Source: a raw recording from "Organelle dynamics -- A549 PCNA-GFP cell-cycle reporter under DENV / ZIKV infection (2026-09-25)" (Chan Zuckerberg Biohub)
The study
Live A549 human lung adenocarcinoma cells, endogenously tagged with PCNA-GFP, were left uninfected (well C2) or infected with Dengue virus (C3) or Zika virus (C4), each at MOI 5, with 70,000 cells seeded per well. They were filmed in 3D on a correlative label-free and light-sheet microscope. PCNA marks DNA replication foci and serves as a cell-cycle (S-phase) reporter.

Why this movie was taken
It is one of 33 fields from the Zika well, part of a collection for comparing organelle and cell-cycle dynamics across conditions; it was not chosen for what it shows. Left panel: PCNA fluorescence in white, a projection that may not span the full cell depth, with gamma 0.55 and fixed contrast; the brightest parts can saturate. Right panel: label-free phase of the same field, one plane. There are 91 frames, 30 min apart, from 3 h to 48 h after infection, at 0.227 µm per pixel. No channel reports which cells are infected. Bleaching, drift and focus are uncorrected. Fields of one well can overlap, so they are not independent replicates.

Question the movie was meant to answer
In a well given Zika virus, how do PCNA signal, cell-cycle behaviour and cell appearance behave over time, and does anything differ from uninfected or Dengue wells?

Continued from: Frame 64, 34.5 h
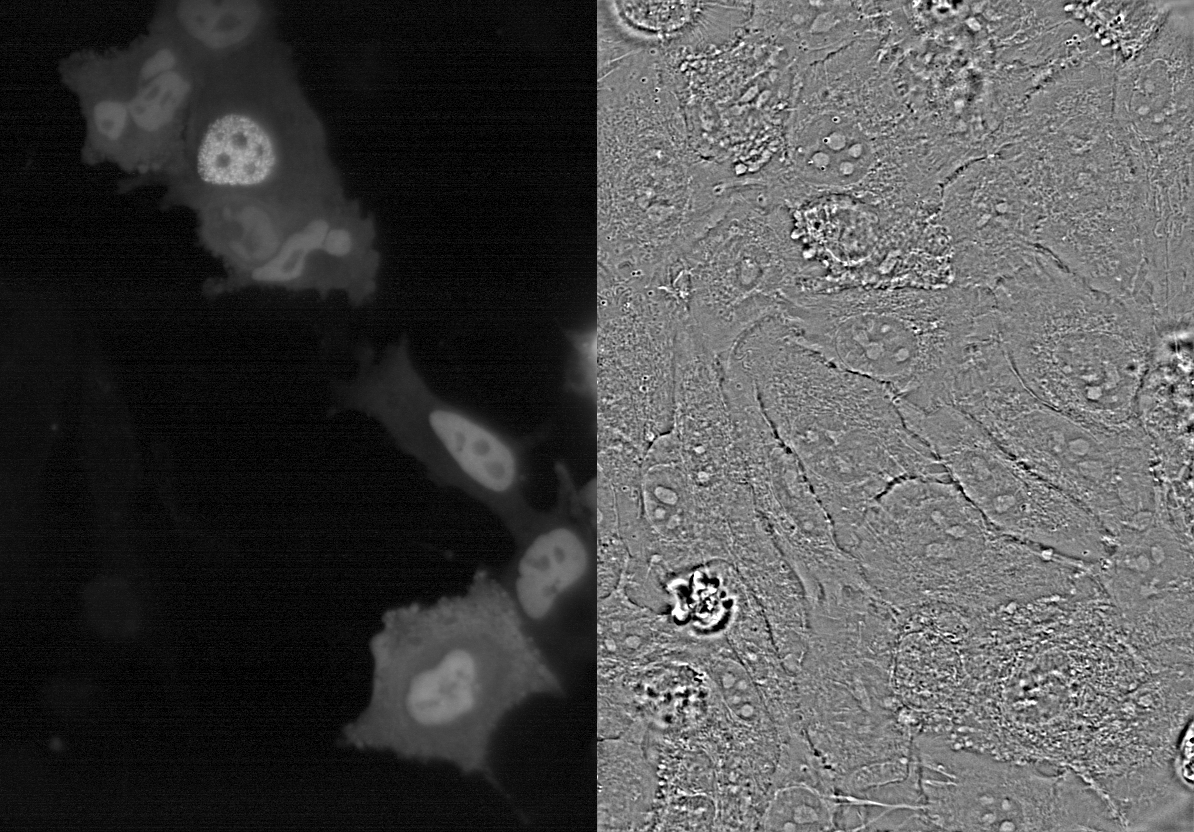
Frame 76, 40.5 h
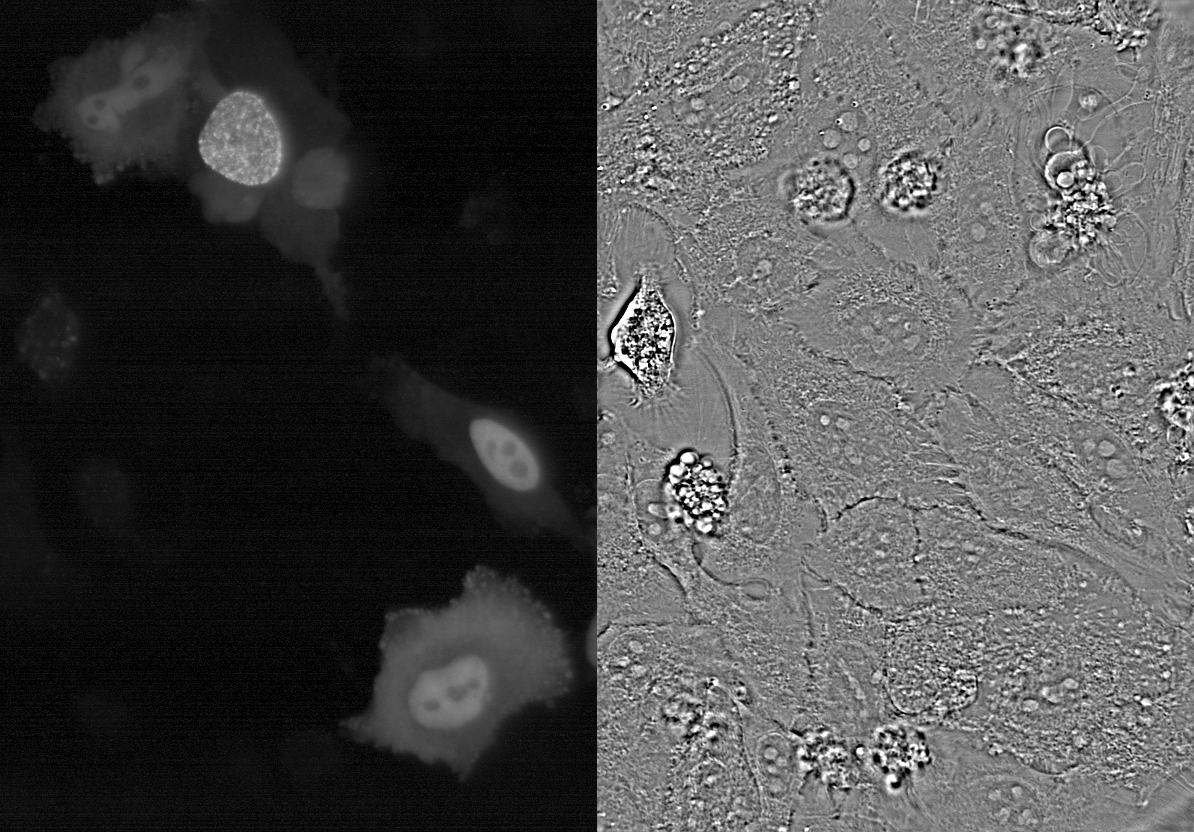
Cell death now spreads through the field. The lower abnormal pair of PCNA-tagged sisters both die. The one with the curved nucleus collapses first, blebbing at 35.0 h and becoming a compact, refractile body that still holds GFP by 35.5 h. Its sister with the serpentine nucleus stays spread until 39.0 h, then by 39.5 h its nucleus breaks into small bodies and it rounds up, probably by apoptosis. The sisters died about 4.5 h apart, so neither death simply carried the other along. Faulty mitosis, Zika or both could explain them.

Several untagged cells also contract into blebs, including one on long retraction fibres by 37.5 h and one at the left edge by 38.5 h. Yet another rounds into two smooth bodies at 39.5 h and flattens as a pair by 40.5 h, so division continues.

The fourth daughter is still replicating about 9 h into S phase, its nucleus larger and its foci now along the rim, suggesting mid S. The in-frame isolated daughter stays smooth 11 h after birth.

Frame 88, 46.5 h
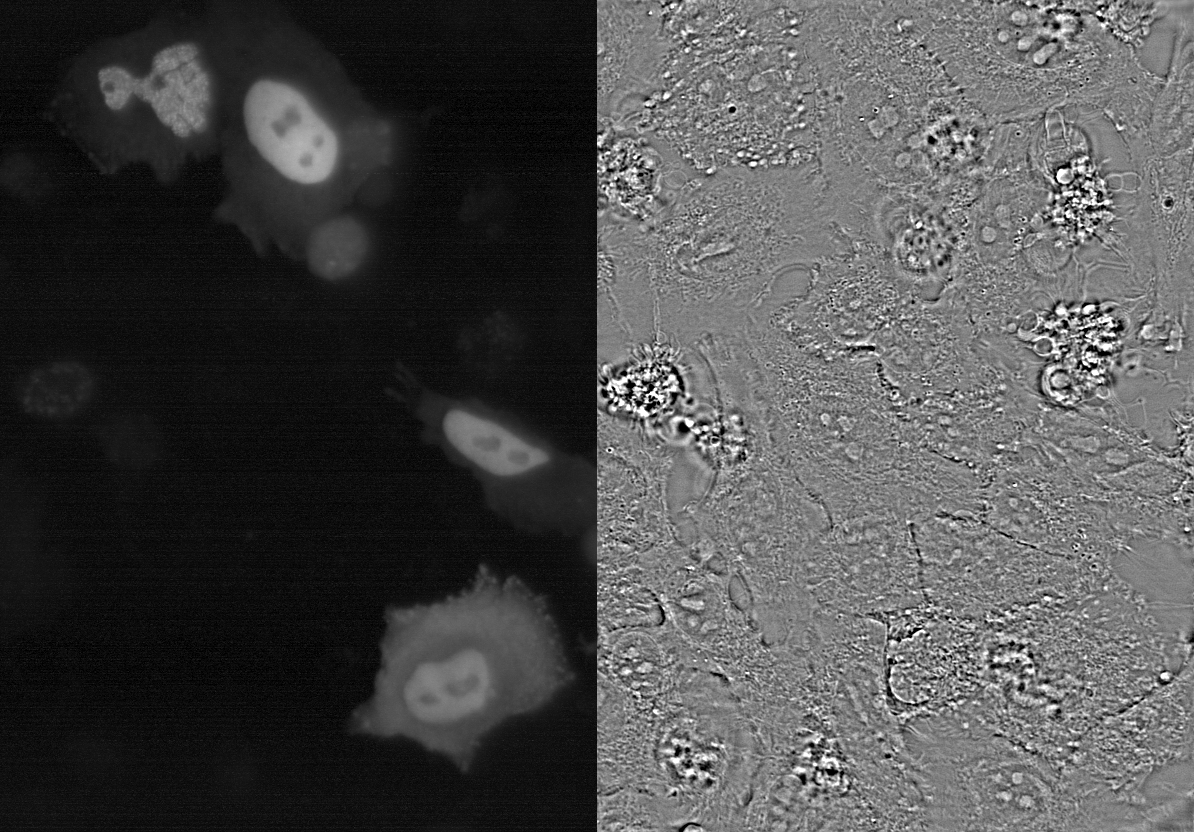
Two PCNA-tagged cells change cycle stage. The late-starting fourth daughter finishes replicating its DNA: its fine and rim foci brighten at 42.5 h, merge into fewer, larger late-S foci by 44.0 h and leave only a few spots by 45.0 h as PCNA is unloaded. S phase thus lasted about 13.5 h, somewhat longer than in its relatives. The enlarged nucleus stays smooth around its nucleoli at 46.5 h, probably in G2.

The upper cell with a lobed nucleus enters S phase despite its shape. Its nucleus is dim and smooth at 41.5 h, then discrete foci light up across all its lobes at 42.0 h, about 13.5 h after birth. The lobes fill with dense grain while cytoplasmic GFP nearly halves between 43.0 and 46.5 h, as expected when the clamp is drawn onto chromatin. The cell stays spread, arguing against apoptotic condensation. The in-frame isolated daughter, 17 h after birth, and the older GFP cell remain smooth.

Death continues: the contracted cell at the left edge becomes a blebbed mass by 43.5 h, and another appears at 44.0 h. Division does too: two untagged cells round on retraction fibres at 44.5 h and each is a pair of adjoining cells at 45.0 h, flattening by 45.5 h. Zika could contribute to the deaths, but infection is unmarked.

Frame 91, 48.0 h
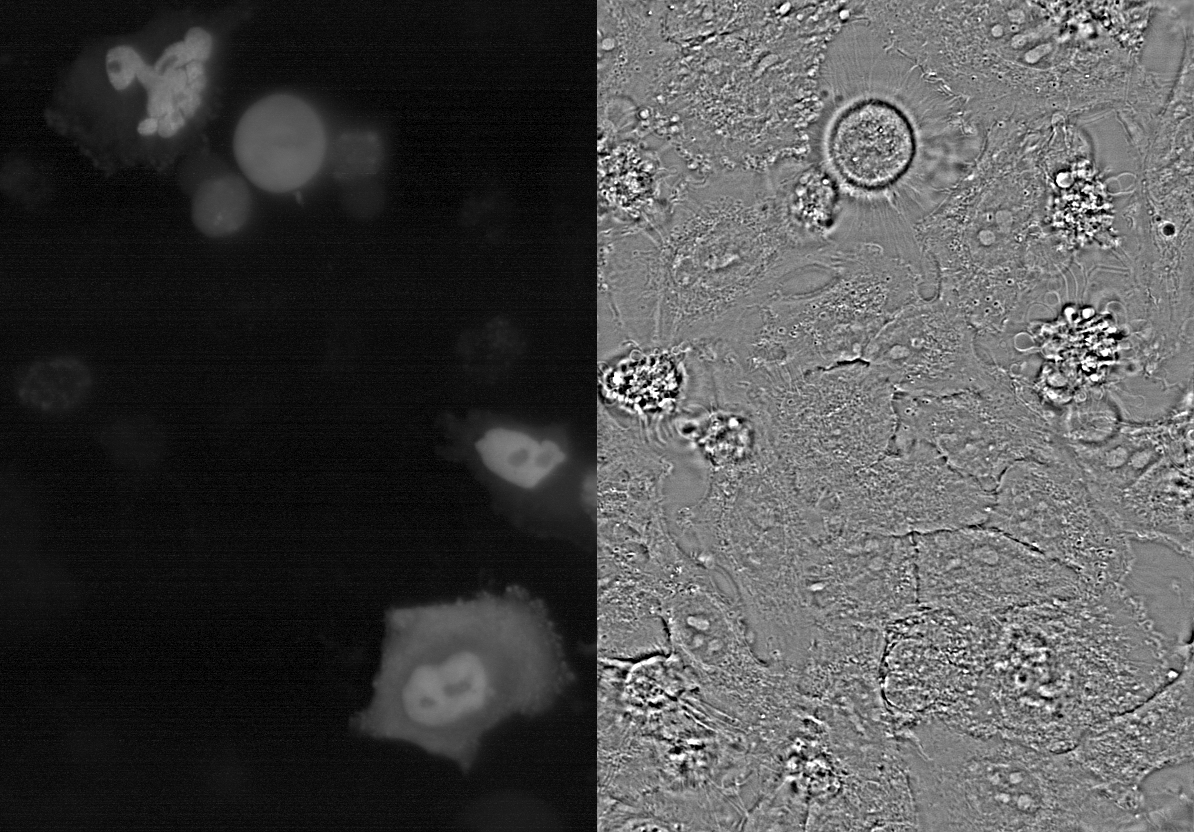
The late-starting fourth daughter enters mitosis, so its long G1 and slow S phase delayed the cycle without blocking it. By 47.5 h it has rounded on radial retraction fibres, with GFP throughout after envelope breakdown and a darker central band, probably aligned chromosomes excluding PCNA. G2 lasted about 2 to 2.5 h, as in its relatives. The trailing fibre shortens by 48.0 h, but no anaphase is visible before the movie ends.

The lobed upper nucleus loses much of its grain by 47.5 h, and its lobes become smoother, rounder and more distinct. This comes only about 5.5 h after its first foci, far short of the 10 to 13.5 h its relatives spent in S phase, so completed replication is unlikely. Premature PCNA unloading, foci too fine to resolve or early apoptotic condensation could each explain it. The isolated daughter's nucleus shortens and becomes notched without foci, 18.5 h after birth. The older GFP cell remains smooth.

An untagged central cell contracts on retraction fibres at 47.5 h and is flat by 48.0 h, with no clear daughter pair. Cycling and death thus coexist at 48 h, but without an infection marker neither can be tied to Zika in any one cell.

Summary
PCNA, the sliding clamp of DNA replication, gathers in foci during S phase and spreads through the nucleus in G1 and G2. It fills the cell when the envelope breaks down, so it timed a few A549 cells. Two nuclei finished S phase by 3.5 and 5.5 h and divided by 5.5 and 8 h. Three of their four daughters entered S at 13 to 15.5 h, after 8 to 9 h in G1. They replicated for roughly 10 to 13 h and began dividing at 26.5 to 29 h, after about 2 to 2.5 h in G2. The fourth entered S only at 31.5 h, finished by about 45 h and was in mitosis by 47.5 h. Two of the three second-round divisions left misshapen or multiple nuclei. Both sisters from one of these died, at about 35 and 39.5 h; a lobed daughter of the other entered S phase at 42 h. The large GFP cell died at 22 h, and further blebbing deaths accumulated from about 27 to 29 h, while untagged cells kept dividing and the sheet closed its main gap.

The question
The movie answers partly. It shows that S phase and mitosis persist in a Zika-exposed well: foci at 3, 13.5, 24.5, 32.5 and 42 h, divisions at 5.5, 8 and 27 to 29.5 h, untagged pairs at 45 h and a mitotic sphere at 48 h. Cell appearance worsens, from intact spread cells at 3 h to several blebbed, refractile bodies by 48 h. Coarse granularity came and went from 8 h, so it does not reliably mark damage.

Death is what differs in the fields compared. At 38 h this field holds about seven blebbed bodies, another field of the same well about fifteen and a Dengue field about six, whereas three uninfected fields stay almost free of them and have only a few by 48 h. That fits a viral effect, but there is one well per condition and fields of a well may overlap. No cell-cycle slowing is evident: one uninfected sister pair spent about 15 h in S phase. Lobed nuclei and cytoplasmic GFP also occur in uninfected cells, so neither is a Zika signature. Infection is unmarked and few cells are tagged, so no single delay or death can be assigned to the virus.

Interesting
1. Sister cells differed greatly in G1, about 8 h against 23.5 h. In other human cells, damage from the mother's S phase raises p21 in G2 and the daughters' G1; both sisters usually behave alike, but one alone arrests in about 14% of divisions (PMC5364389). That could explain this, as could crowding or infection. The delay is clear, the cause a guess. Tracking many sister pairs in all wells with p21 and viral-antigen staining would test it.

2. Abnormal nuclei followed two of three second-round divisions, yet one cleft or pinched pair largely recovered its shape by 34.5 h. In the pair that died, nuclei bent around GFP-poor hollows. Missegregation or faulty envelope reassembly is possible; so is pressure from a perinuclear mass, since flaviviruses gather ER into perinuclear replication compartments (PMC10754076). I am fairly sure of the shapes, not the mechanism. Chromatin, lamin and double-stranded RNA labels, followed by daughter fate, would test it.

3. Two cells with strong cytoplasmic GFP showed no foci, one until death at 22 h and the other for all 45 h. They may be arrested, or carry cleaved or excess GFP that hides foci. The absence of visible foci is fairly certain; arrest is not. EdU labelling with untagged PCNA staining, and blots for free GFP, would distinguish these.

